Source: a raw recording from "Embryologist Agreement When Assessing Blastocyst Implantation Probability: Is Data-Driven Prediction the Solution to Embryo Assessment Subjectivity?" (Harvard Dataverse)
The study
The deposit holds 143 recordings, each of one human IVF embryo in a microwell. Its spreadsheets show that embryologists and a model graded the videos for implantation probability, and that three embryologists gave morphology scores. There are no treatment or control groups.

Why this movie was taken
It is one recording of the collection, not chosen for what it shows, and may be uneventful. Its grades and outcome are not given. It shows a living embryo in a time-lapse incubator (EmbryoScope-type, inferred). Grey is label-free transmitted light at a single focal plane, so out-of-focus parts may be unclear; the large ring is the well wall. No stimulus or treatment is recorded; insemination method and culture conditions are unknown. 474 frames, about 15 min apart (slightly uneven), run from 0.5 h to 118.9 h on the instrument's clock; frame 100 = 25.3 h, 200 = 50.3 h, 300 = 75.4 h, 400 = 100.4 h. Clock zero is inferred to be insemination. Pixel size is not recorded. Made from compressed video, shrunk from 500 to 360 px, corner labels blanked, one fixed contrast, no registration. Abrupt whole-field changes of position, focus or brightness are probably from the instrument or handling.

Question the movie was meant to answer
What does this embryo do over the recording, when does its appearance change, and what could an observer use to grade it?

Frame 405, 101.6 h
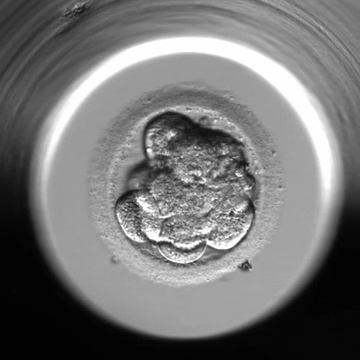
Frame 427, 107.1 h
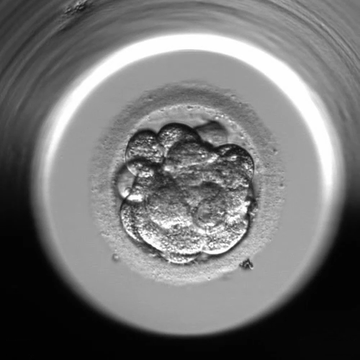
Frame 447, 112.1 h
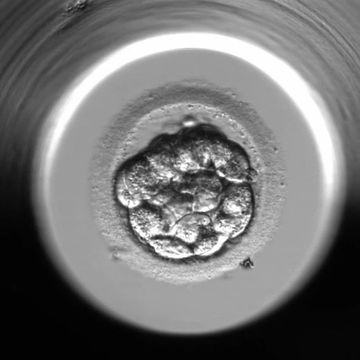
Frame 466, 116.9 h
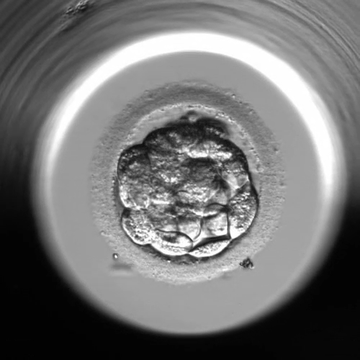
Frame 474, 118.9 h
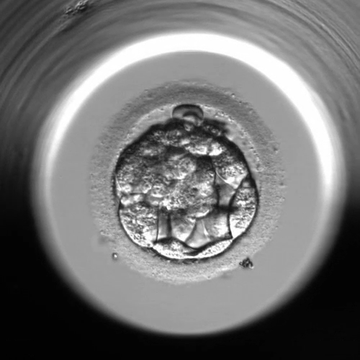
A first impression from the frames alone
Internal partitions change from curved to straight taut bridges that meet cusps in the outer cells. At 111.9 to 112.1 h the internal membranes are curved and slack; at 116.9 to 118.9 h they are straight and span the clear spaces, and some outer cells' inner faces come to points where bridges attach. Straightness and cusps suggest tension, as if inner and outer cells stay attached at points while fluid pries them apart. Cytoplasmic strings between trophectoderm and inner cells are described in human blastocysts; here the structures appear while the embryo is unexpanded and divide the space into several chambers. Whether they are cell processes, residual contacts or walls between separate lumens is unknown.

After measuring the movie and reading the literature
Walls between pockets in an early human blastocyst
Walls cross the first fluid pockets of an early human embryo, but none of the three that could be followed went steadily from slack to taut; the pockets vanished from view for about an hour or less in between, and whether the walls are cell attachments or cell edges seen in projection is untested.

None of the tests that would show tension or attachment can be run on this recording: there is one focal plane, no marker and no cutting. What can be checked is shape, place and timing.

Late on day 5 clear pockets open between the outer cells and a granular inner mass, with sharp lines across them. Some lines meet pointed corners of outer cells, but not most: at frame 474 two of five do, while three end partway along an inner face.

The proposed change from slack to taut fails in all three walls followed. The conspicuous early curve is the top of a rounded granular cell. The right wall is nearly straight in all 15 traced frames, with a slight bow in three. The middle wall is clearly curved by eye at 460-461, bowed at 462-465, straight at 468 and bowed again at 470-474. The left wall was already straight when first traceable. Synthetic arcs show that the method detects bends of the claimed size.

Between frames 456 and 457 the pockets vanish from view, returning by 460, after 0.5 to 1.0 h. The local correlation falls to 0.43, the lowest of 34 steps, although other steps reach 0.52-0.58; the background stays at 1.0. The camera did not cause this. Closure is likely, but the embryo turning or moving in depth is not excluded, and only one of eight edge rays shows a clear inward step. The first reader's stills skipped this interval, so excerpting probably created the simple sequence.

Paired lines move apart at the end: the left gap goes from 6 to 11-12 px, while the middle gap widens at one height and hardly at another. This favours faces or sheets over a single stretched thread.

Straight-edged pockets appear in three of three other embryos, clear corners in two, and a distinct thin thread in one. Some windows later read as faces of flat outer cells. During collapse in OITB_401 some straight-edged pockets persist and others are lost, so that evidence is mixed.

The best account is ordinary cavitation, with leftover contacts and cell edges in projection both contributing. How much is contact is unknown. The right wall reappears 2-3 px from its earlier place, but it drifts anyway and a fixed cell border would do the same.

The source paper could not be opened; its record mentions grading only. The nearest opened paper, PMC10366360, already proposes that contacts made at compaction are drawn into strings by blastulation. What remains is a close description of one embryo, of modest interest.

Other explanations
1. Cell edges or outer-cell faces above or below the focal plane, no bridge: about 0.5 as the main source (overlaps the mixture). For: 3 of 5 lines end partway along an inner face at frame 474, the middle pair straddles a border, and windows in OITB_401 and MCIS_1390 later read as polygonal outer-cell faces. Against: the right wall looks as sharp as in-plane edges, by eye, and meets a corner. Projection in a single plane could therefore have produced much of the bridge appearance.
2. True cytoplasmic strings: about 0.15 for these lines. MCIS_1390 frames 399-404 shows a much thinner thread ending at a kinked membrane.
3. Rising tension as the cause of a shape change: about 0.1. 0 of 3 walls fit, though the middle wall did straighten between 460-461 and 468. In OITB_401 upper-right and lower-left straight-edged pockets persist through blebbing collapse, but right-side windows are lost, so this evidence is mixed. Steady tension is not excluded.
4. Embryo turning or moving in depth at 456-457, instead of pockets closing: about 0.3, untested. Camera refocus or stage shift: below 0.05.
5. Excerpting: likely behind the curved-to-straight reading, because the first reader's stills jump from 112.1 h to 115.4 h and miss the disappearance. No averaging was applied; compression and shrinking could soften lines but not remove pockets for three frames.

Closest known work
Nearest opened: PMC10366360 (passages, results and discussion). Strings in 169 of 208 human blastocysts (81%), thin or thick, visible during blastocyst formation; the authors could not see them grow out and propose that they form during compaction and are elongated by blastulation. Same: the idea that inner and outer cells stay joined and are drawn apart by the cavity. Differs: these lines are not shown to be strings or to become them. Left as new: only a frame-by-frame description of early partitions through a brief disappearance in one embryo.
PMC9366165 (passages opened): strings in 79% of 1,267 transfer cycles, linked to outcome; outer-cell migration offered as origin. No early partitions or straightness in the passages read.
PMC10656516 (passages opened): vesicle and modelling work on hydraulic opening of adhesions, citing Dumortier 2019 for mouse; same physical idea, not human embryos.
Ebner 2020 and Salas-Vidal and Lomeli 2004 were met only as citations; not opened.

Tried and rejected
Automatic embryo area by texture and polar dynamic programming jumped by thousands of pixels between near-identical frames; no contraction figure is given. Low-texture segmentation missed visible pockets. Middle-wall traces at 460-461 jumped onto neighbouring edges, and those at 466-467 have jitter 0.07-0.10; none is used. A test of whether the right wall's foot stays with the outer-cell notch failed: the detected notch jumped between x 209 and 241. Earlier statements that all walls land at outer-cell borders, that the edge moved inward at lower right, and that doubling appeared only near the end were withdrawn after checks. Tension cannot be measured here.

